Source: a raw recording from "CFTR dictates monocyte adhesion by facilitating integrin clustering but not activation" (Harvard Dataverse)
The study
The authors ask how CFTR, the channel mutated in cystic fibrosis, affects monocyte adhesion and the integrins involved. The flow-chamber set covers three experiment days, with or without the chemokine CCL2 and with 0, 10 or 50 µM CFTR inhibitor.

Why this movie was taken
It is one of many short fields recorded to compare these conditions, and was not chosen for what it shows. Here there is 10 µM inhibitor (compound and timing not recorded) and no CCL2 (inferred from the folder label). Cell source is not recorded; other folders use human blood monocytes. The paper describes a P-selectin and ICAM-1 coating. Single panel, greyscale transmitted light with DIC-like relief; no fluorescence, so integrins cannot be seen. Dark bands at top and bottom appear to be channel walls. Flow runs right to left (inferred from motion); shear stress and time since perfusion began are unknown. 30 raw frames, 0.1 s apart, 0 to 2.9 s (rate inferred), about 0.97 µm per pixel (inferred), no registration or shading correction. 'Adherence' names the assay, not each cell's behaviour. Cell density varies between fields, and one short field cannot show an inhibitor effect.

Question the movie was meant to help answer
How do monocytes behave on the coated surface under flow with this inhibitor dose and no CCL2?

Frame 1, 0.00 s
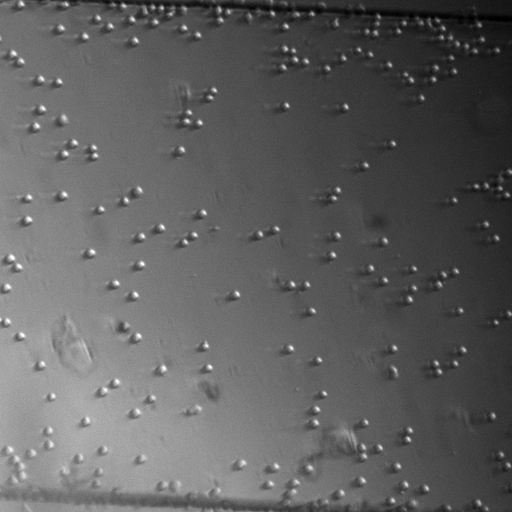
The cells, presumably human monocytes, have been perfused over a surface that stands in for inflamed vessel wall. In monocyte adhesion generally, PSGL-1 on the microvilli forms brief bonds with P-selectin; each bond forms and breaks under load, so a cell rolls far more slowly than free fluid. Chemokine signals such as CCL2 can then switch β2 and α4 integrins to high affinity, and β2 integrins such as LFA-1 grip ICAM-1 to arrest the cell. With CCL2 absent here, this coating offers selectin tethering and ICAM-1 without that added trigger. The experiment asks how monocytes behave when CFTR is inhibited at 10 µM, a dose whose effect one field cannot isolate.

Well over a hundred cells lie in similar focus across the channel floor, so many are probably at or very near the coating. Nearly all are round, with no obvious spreading or polarised front, which fits rolling, recent arrest or cells merely settled there. Many sit in pairs or short strings, perhaps because captured cells snag others, though chance crowding could do the same. They are also dense along the channel walls, where slower flow may favour contact. Only displacement in later frames can separate rolling from firm adhesion.

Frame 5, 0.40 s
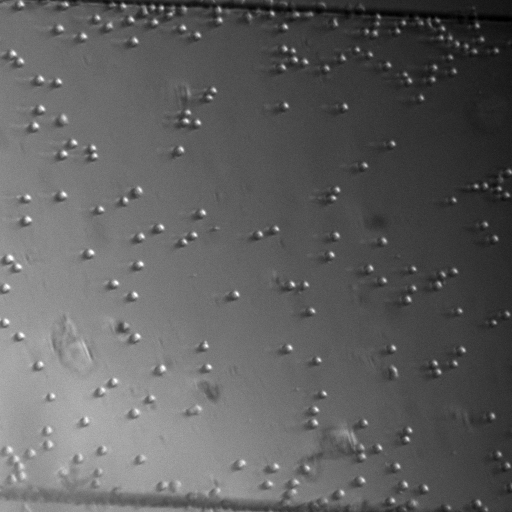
The monocytes are creeping downstream while bound to the coating, which fits selectin-type slow rolling. Most shift only about 0.4 to 1.5 µm in 0.4 s, a typical speed near 1.6 µm/s, while surface debris stays put, so this is cell movement and not stage drift. The flow itself is fast: between 0.2 and 0.3 s an unbound cell sweeps along the lower wall, drawn out into a faint streak about 230 µm long in one 0.1 s frame, roughly 2 mm/s. The creeping cells therefore move about a thousand times slower than that free cell, so weak flow past settled cells cannot explain them; bonds must hold them, probably P-selectin with PSGL-1.

At 0.4 s a cell beside the upper wall lets go and begins to streak downstream, probably because its last load-bearing bonds broke. Neighbours elsewhere creep at different speeds, as expected if each has its own number of bonds. LFA-1 may also help: in neutrophils, P-selectin binding can activate β2 integrins locally within a second and without chemokine, and LFA-1 supports slow rolling (PMC9692129). Pairs keep their spacing and the cells stay round.

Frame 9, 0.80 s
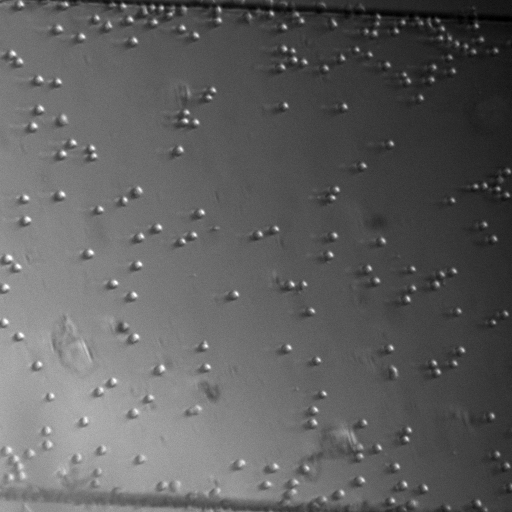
The monocytes keep creeping, and two of them show the slip and recapture of selectin rolling while a third is lost to the flow. In a loose group on the upstream half, one cell moves about 7 µm in this 0.4 s, some 4 µm of it between 0.5 and 0.7 s, looks blurred midway, and is again slow by 0.8 s. Beside the upper wall another slips about 9 µm, partly sideways, between 0.4 and 0.6 s and is then held just upstream of a wall cell. Probably their main load-bearing P-selectin–PSGL-1 bonds broke and new ones caught them; breakage of a single membrane tether makes rolling neutrophils jump forward in this way (PMC4928115).

The cell that let go at the upper wall finds no new hold in view. It is carried along the wall at about 0.8 to 0.9 mm/s and has left the field by 0.8 s, so detachment here means being swept away at once.

Most other cells shift 0.3 to 2 µm. In one mid-channel pair the upstream cell gains about 2 µm on a partner that barely moves, and in another the downstream cell edges ahead while its larger partner stays fixed. Neighbours in nearly the same flow thus hold on differently.

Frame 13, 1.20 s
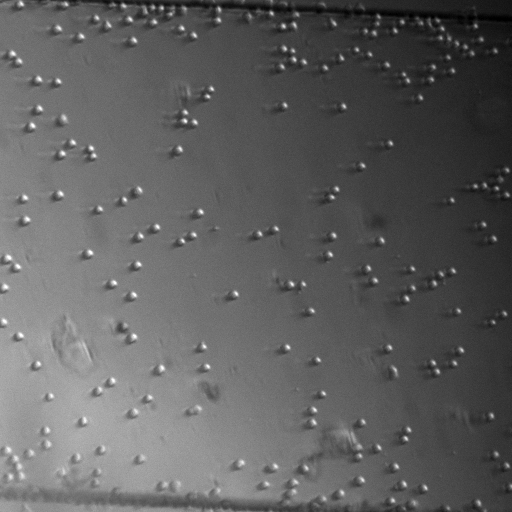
The monocytes remain in slow contact with the coating, and no general change in adhesion is visible. Most creep about 0.4 to 1.8 µm downstream in this 0.4 s, much as before. The mid-channel cell noted earlier edges a little closer to its partner, which is not arrested but creeps at about 1 µm/s. A slow partner of this kind could carry more P-selectin–PSGL-1 bonds or some LFA-1 on ICAM-1.

In the crowd near the upper wall, the cell that slipped earlier slips again, about 8 to 9 µm between 0.9 and 1.1 s, partly sideways away from the wall, and stops just upstream of another cell. It holds for about 0.3 s between its two slips, as expected if a few bonds carry the load, break and are replaced. The stop beside a neighbour also fits collision or flow shielding.

Near the lower wall two unbound cells pass between 0.9 and 1.2 s at about 1 to 2 mm/s. One hesitates near 1.0 s but is not held, so contact alone does not guarantee capture. The bound cells stay round, with no spreading visible, though this is too short a time to expect much.

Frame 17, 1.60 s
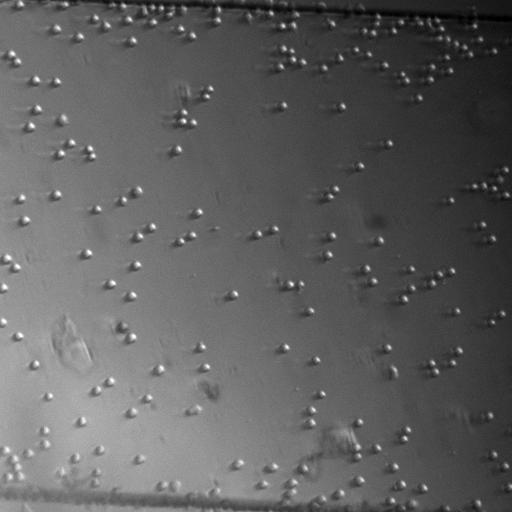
The monocytes stay bound and creeping, and the field as a whole neither releases nor arrests. Most cells move about 0.4 to 1.9 µm in this 0.4 s. In the downstream half, one cell gains about 4 µm and closes on the cell just ahead, which moves only about 0.5 µm. Most of that gain, about 3 µm, comes between 1.3 and 1.5 s, in a small step, as expected if a few rear P-selectin–PSGL-1 bonds let go and others soon took the load.

Farther downstream, two cells advance about 2.3 to 2.5 µm, while a large round cell a little upstream does not measurably move. Such different behaviour in nearly the same flow points to bonding that varies from cell to cell, though differences in cell size or height could contribute.

This catching-up also suggests how some pairs arise: a faster roller reaches a better-held cell. It does not show that the two cells adhere to each other. The still cell remains round, so LFA-1-mediated arrest stays only a possibility.

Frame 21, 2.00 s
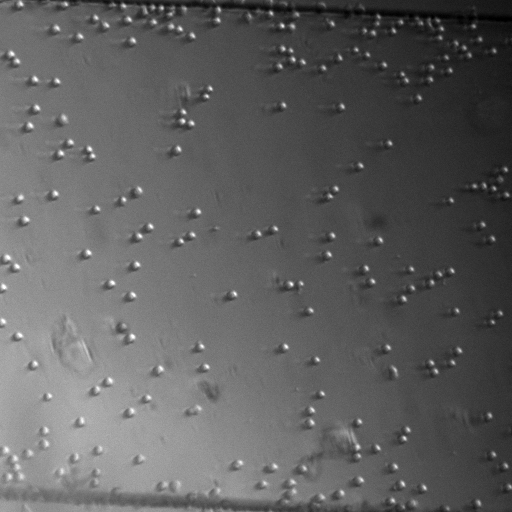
While most monocytes creep on, one lets go and is captured again far downstream. A member of the string near the upper wall is in place at 1.7 s and gone at 1.8 s. It sweeps along the wall as a streak through two frames, some 270 µm at about 1.3 mm/s or more, and stops at 1.9 s just downstream of a slow cell, where it is sharp and nearly still at 2.0 s. This is tethering from flow: its last bonds probably broke, and new P-selectin–PSGL-1 bonds with the coating caught it. It stops close beside another monocyte, so a cell–cell bond such as L-selectin with PSGL-1, or shelter from the flow, may have helped.

The creeping cells mostly move 0.4 to 1.8 µm in this 0.4 s. In the downstream half, one covers about 2.5 µm fairly evenly while a neighbour shifts only about 0.5 µm. The even creep suggests small, overlapping bond turnover rather than loss of every load-bearing bond at once. In a cluster of three, the upstream cell gains about 1 µm on its partner, mostly in a short step, and a nearby pair narrows its gap by about 1.5 µm. No spreading is visible, and LFA-1-mediated arrest remains unproven.

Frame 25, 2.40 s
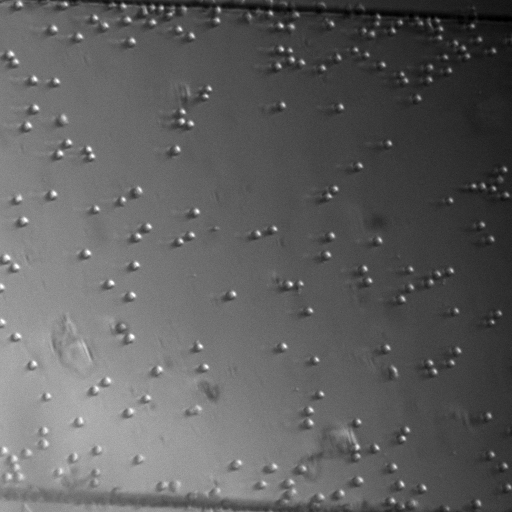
The newly captured monocyte near the upper wall loses its hold again, so its tether was brief. It stays beside its slow neighbour, barely moving, at 2.0 and 2.1 s, begins to slide at 2.2 s, and at 2.3 s is being swept downstream along the wall at about 1 mm/s. A hold of about 0.3 s fits a few P-selectin–PSGL-1 bonds that broke before more could form. The neighbour stays on the surface and keeps creeping slowly, so whatever linked the two was no stronger than the flow.

The rest keep creeping without a general release or arrest. Most move about 0.4 to 1.5 µm in this 0.4 s, and the fastest in the open channel about 3 µm. Unequal grip still shows: in an upstream pair one cell advances about 3 µm, half of it in a small step after 2.3 s, while its companion moves about 1 µm, and one large downstream cell shows no measurable displacement. Continuous bond turnover, probably P-selectin–PSGL-1 with or without LFA-1, sets this slow pace. The remaining cells stay round, and stillness this brief does not establish LFA-1-mediated arrest.

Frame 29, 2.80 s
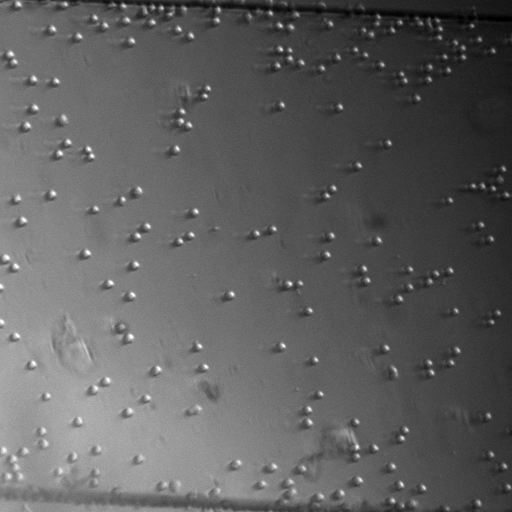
The monocytes go on creeping, with small unequal steps, while another unbound cell passes without being caught. Between 2.5 and 2.7 s that cell sweeps along the upper wall at about 2.2 mm/s, past many bound cells, so capture from flow is not automatic even over a crowded coating.

Most bound cells advance about 0.4 to 1.9 µm in 0.4 s. In the upstream half, one member of a side-by-side pair gains about 2.7 µm, mostly after 2.6 s, while its companion moves about 1 µm. Another cell nearby gains a similar distance, fastest before 2.6 s, while its neighbour moves less than 1 µm. Such brief gains fit the loss and replacement of a few load-bearing bonds, probably P-selectin–PSGL-1, though contacts between crowded cells could contribute.

Very few round cells in the open channel show no measurable displacement. LFA-1 on ICAM-1 could hold them without CCL2, but nonspecific sticking explains them equally well. Over 2.8 s this field thus shows steady slow rolling under fast flow, with rare release and brief recapture, and no general release, proven arrest or visible spreading. It cannot say whether 10 µM inhibitor shaped that behaviour.

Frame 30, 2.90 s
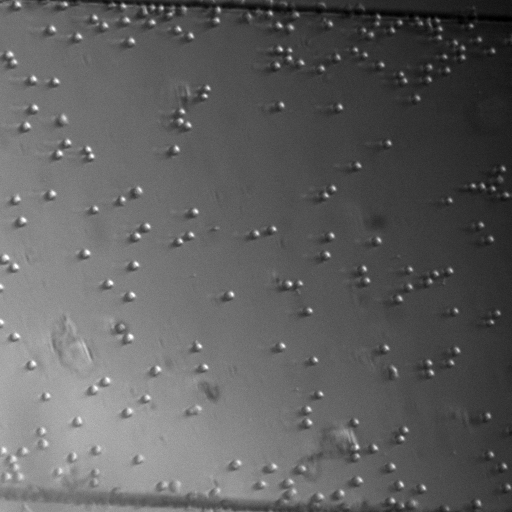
The monocytes hold almost the same positions over this last 0.1 s. Most move about 0.1 to 0.3 µm, which is their usual creep, and the downstream member of a mid-channel pair takes a step of about 1.2 µm. At the creeping pace seen earlier, a cell would cover only about 0.2 µm in this time, so the apparent stillness is not new arrest. Selectin-type bonds, probably P-selectin–PSGL-1, could hold a cell this long between small steps, and LFA-1 is not needed to explain it.

No cell clearly detaches, makes a large slip or spreads, and the pairs keep their spacing. The faint streaks beside many cells lie on their downstream side, so they are not load-bearing membrane tethers, which trail upstream. They are probably optical, although neutrophils rolling at high shear can throw broken tethers forward as slings (PMC4928115), and transmitted light cannot exclude that. The movie ends with slow, uneven rolling as the best reading, because cells released during it were carried off hundreds of times faster than these bound cells creep.

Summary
Monocytes in fast flow are held on the coating by short-lived bonds, probably PSGL-1 on P-selectin. As bonds break and re-form, the cells creep downstream, and activated LFA-1 on ICAM-1 could slow or stop them. None of these molecules is visible here.

Well over a hundred mostly round cells lie on or near the floor, and most creep throughout while surface debris stays fixed. Open-channel cells typically travel 3 to 8 µm in 2.9 s, about 1 to 3 µm/s, and the fastest about 17 µm. Most move steadily and few pause, but some step: one slips about 4 µm between 0.5 and 0.7 s, another about 3 µm between 1.3 and 1.5 s. A cell by the upper wall slips twice, at 0.4 to 0.6 and 0.9 to 1.1 s. Unbound cells cross near the walls as streaks at about 1 to 2 mm/s, hundreds of times faster, so the creeping cells are bound and not drifting. One wall cell lets go at 0.4 s and is lost. Another lets go between 1.7 and 1.8 s, travels about 270 µm, is caught at 1.9 s, and is swept off again by 2.3 s. The population shows no general release, progressive arrest or clear spreading.

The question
This movie answers it partly. With 10 µM inhibitor and no CCL2, most monocytes roll slowly and fairly steadily, a few are released, and only two clearly round cells in the open channel stay fixed, with some more at the walls. Frames from 0.4 to 0.8 s show slip and release, and those from 1.7 to 2.3 s show release, capture and loss. The fixed cells are the best candidates for firm adhesion, but 2.9 s cannot exclude long pauses or nonspecific sticking.

It does not show whether the inhibitor changed anything, nor which integrins act. In one untreated field of the same day cells also creep, a little faster (median about 6.6 against 5 µm in 2.9 s); in one field with CCL2 and 50 µM inhibitor most hold still. Single fields prove nothing about dose. That needs many matched fields at known shear across experiment days.

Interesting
1. A large round cell in the downstream half stays within 0.2 µm for all 2.9 s while its close neighbour creeps about 3 µm. LFA-1 may hold some cells without CCL2; in neutrophils P-selectin binding can activate β2 integrins locally within a second (PMC9692129). The immobility is clear; the cause is uncertain. Test with minutes-long recordings, stepped shear, and β2- or α4-blocking antibodies.

2. Neighbours may slow or catch a cell. One mid-channel cell advances about 6 µm toward a slow partner by 1.6 s, then only about 1 µm more. In a cluster of three, the upstream cell is displaced sideways as it closes in. The cell caught at 1.9 s stopped beside another monocyte. But one downstream cell kept outpacing its partner after closing in, so slowing is not the rule. This could be collision, flow shielding or cell–cell bonding through L-selectin and PSGL-1. Confidence is moderate for the events, low for the mechanism. Track many encounters, dilute the cells, and block L-selectin.

3. A few irregular or elongated bodies never move. They could be flattened, firmly adherent cells left from earlier perfusion, or debris. Confidence that they are cells is low. Stain for DNA and CD14, and record from the start of perfusion.

